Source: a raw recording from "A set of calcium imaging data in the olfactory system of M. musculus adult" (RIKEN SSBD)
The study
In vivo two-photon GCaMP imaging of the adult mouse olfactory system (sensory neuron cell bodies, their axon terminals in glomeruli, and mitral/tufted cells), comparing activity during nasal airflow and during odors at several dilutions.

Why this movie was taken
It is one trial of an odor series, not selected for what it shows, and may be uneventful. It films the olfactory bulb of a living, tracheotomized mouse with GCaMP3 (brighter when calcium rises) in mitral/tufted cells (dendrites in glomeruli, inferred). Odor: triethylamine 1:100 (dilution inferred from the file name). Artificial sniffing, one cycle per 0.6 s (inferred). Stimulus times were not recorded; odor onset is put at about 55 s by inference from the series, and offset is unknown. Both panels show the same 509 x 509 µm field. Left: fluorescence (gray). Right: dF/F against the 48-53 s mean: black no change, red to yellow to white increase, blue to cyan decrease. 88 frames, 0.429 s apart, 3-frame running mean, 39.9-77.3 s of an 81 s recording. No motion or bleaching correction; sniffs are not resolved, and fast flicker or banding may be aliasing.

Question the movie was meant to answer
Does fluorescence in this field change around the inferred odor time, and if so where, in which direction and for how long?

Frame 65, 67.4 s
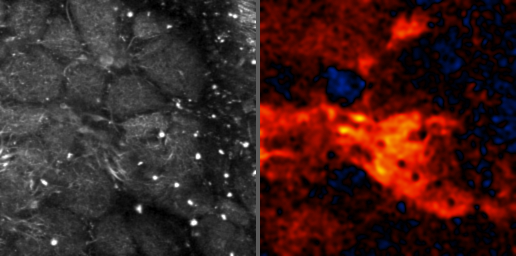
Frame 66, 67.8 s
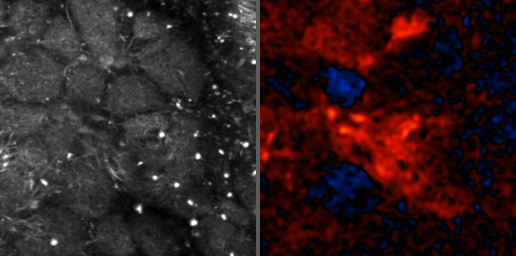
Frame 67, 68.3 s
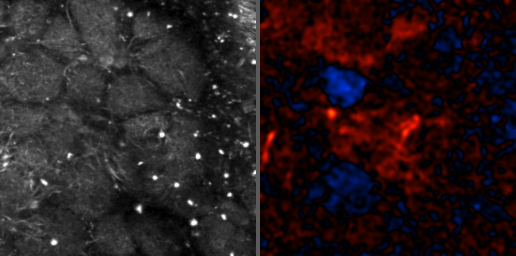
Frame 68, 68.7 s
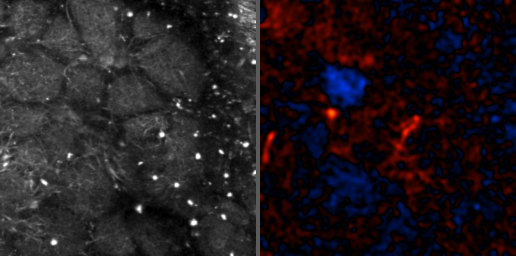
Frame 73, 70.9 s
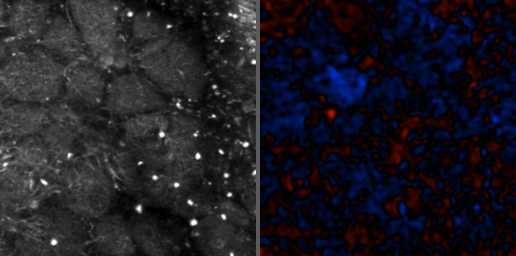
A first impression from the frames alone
One glomerulus is briefly excited, near baseline during the plateau, then suppressed as its neighbours' excitation collapses. Its tuft neuropil rises near 56.7 s and is within its pre-odor range by 59-60 s. It falls clearly below that range only from 67.4 s, reaches about -14% near 69 s, and recovers in place by about 74.7 s. Simple lateral inhibition scaled to neighbouring activity should be deepest during the plateau, yet the dip deepens as that activity falls. Possible causes are inhibition that outlasts its drive, weak residual excitation or scattered light masking steady inhibition until the collapse, or loss of spontaneous receptor input. The sharp outline and recovery argue against bleaching or drift. A second trial of the same odor and field shows the same glomerulus undershooting, deepest at the same stage.

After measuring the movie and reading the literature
Glomerulus dimmed throughout odor, masked by neighbours' glow
In both trials examined, one small glomerulus in one mouse olfactory bulb brightened for about two seconds at odor onset and then fell below its resting level; the apparently late fall in this movie is probably an earlier, sustained one that was hidden by light from brighter neighbours until their response ended.

No blank trial, valve record, reference channel or receptor-terminal movie was available, so what suppresses this glomerulus, and whether the fall follows odor offset, are untested. What follows concerns one glomerulus in two trials.

The dip is there. In this movie the glomerulus brightens by a third at 56.7 s, sits at or slightly below rest in the plateau (0 of 18 frames below its pre-odor minimum), then lies below it on 14 of 14 frames from 67.4 to 73.0 s, reaching -14% at 69.1 s and recovering in place. Drift, averaging and bleaching do not explain this. The transient, undershoot and recovery repeat in 2 of 2 trials.

The late timing does not repeat. In the second trial 18 of 18 plateau frames are already below the pre-odor range, from 58.8 s, with a further drop to -18% at 69.1 s. So suppression need not wait for the neighbours' collapse.

What steps down at the collapse? If it were the glomerulus's own calcium, the step should be glomerulus-shaped. The contrast between glomerulus and surround is the same in plateau and dip (slopes -0.318 and -0.328; second trial -0.427 and -0.406). The step is -0.011 and +0.021, within the pre-odor null, against -0.221 and -0.128 predicted if it all belonged to the glomerulus; a neighbour that truly steps gives -0.175. The dark rim also brightens in the plateau and loses that light at the collapse. The simplest reading is sustained suppression under a veil of neighbours' light.

Several results limit this. The left half of the glomerulus in this movie keeps a small shaped step. After 30% rim subtraction the plateau is still only 0.51 and 0.77 of the dip, and the same correction leaves a control glomerulus flat in one trial but at -0.08 in the other. Real activity ending in the rim could hide a real step. Other glomeruli also dip mildly after the collapse, one in the main trial and two in the other.

Biphasic and suppressed glomeruli are already known in these cells, as are suppressed glomeruli beside excited ones. The nearest paper opened found suppressed mitral/tufted calcium nearly always paired with suppressed glutamate input, so loss of receptor input is as good a cause as inhibition from neighbours. The source paper could not be read.

The result is a repeatable case of a known response whose apparent timing is probably shifted by stray light; inhibition tied to the end of neighbouring activity is not needed.

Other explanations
1. Inhibition that truly strengthens at, or outlasts, the end of its drive. For: residual deepening after 30% subtraction in 2 of 2 trials, left-half step in main, other glomeruli dipping after the collapse, recovery over about 5 s. Against: whole-G step not glomerulus-shaped in 2 of 2 trials. About 15% as the main cause of timing.
2. Weak residual excitation of G that cancels steady inhibition and ends with the odor. For: G is excited at onset; the plateau differs between trials. Against: this too predicts a glomerulus-shaped step. About 10%; may add to masking.
3. Loss of ongoing receptor input (odor block of the receptor, adaptation). A rival for the source, not the timing. For: PMC8059884 found suppressed M/T calcium nearly always with suppressed glutamate input. Untested here; about as likely as inhibition from neighbours.
4. Drift, bleaching, noise, averaging or display scaling for the dip itself. Against: drift at most 0.25 px, recovery in place, field extreme, repeat. Under 3%.
5. Haemodynamic absorption or focus shift. Against: sharp outline and stable big upper-right glomerulus. No reference channel, so not excluded; under 5%.

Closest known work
NEAREST: PMC8059884 (opened at passages): glutamate imaging on mouse M/T dendrites; pure suppression in 7.2% and biphasic excitation-suppression in 3.5% of glomerulus-odor pairs; suppressed M/T calcium nearly always accompanied by suppressed glutamate. Same: biphasic glomerular response. Differs: other odors, 2-4 s presentations. Left as new: only this example with triethylamine over about 12 s, and how neighbours' light shifts its apparent timing.
PMC8474650 (opened at passages): two-photon M/T glomeruli; 62 of 500 complex responses, including on/off, polarity change on repeated pulses, 9 of 500 suppressed. Differs: repeated pulses; this exact time course not seen in the passages read.
PMC11908152 (opened): M/T glomeruli suppressed beside excited ones, suppression scaling with excitation; discusses out-of-focus light in epifluorescence. Differs: concentration, not timing at response end.
PMC6597857 (opened at passages): inhalation-linked suppression rare in anesthetized M/T cells and dependent on baseline activity.
PMC5823956 (abstract only): out-of-focus neuropil light contaminates ROI traces; the general form of the masking.
PMC6474342 (tried, not openable): selective inhibition among glomeruli, title only.

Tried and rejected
Full rim subtraction made suppression look deepest in the plateau (-0.42 at 59.7 s) but gave false suppression in the left glomerulus (-0.26 main, -0.32 trial 7), so its size and peak time were discarded. High-pass coupling of G to its rim gave coefficients above 1 (1.16, 2.17), unusable as a haze estimate. Automatic dip masks merged G with neighbours in trial 7; a fixed disk was used. Interior-only shape fits were too noisy. Gray-panel percentages run larger than decoded dF/F because of display offset, so raw amplitudes use the decoded panel.

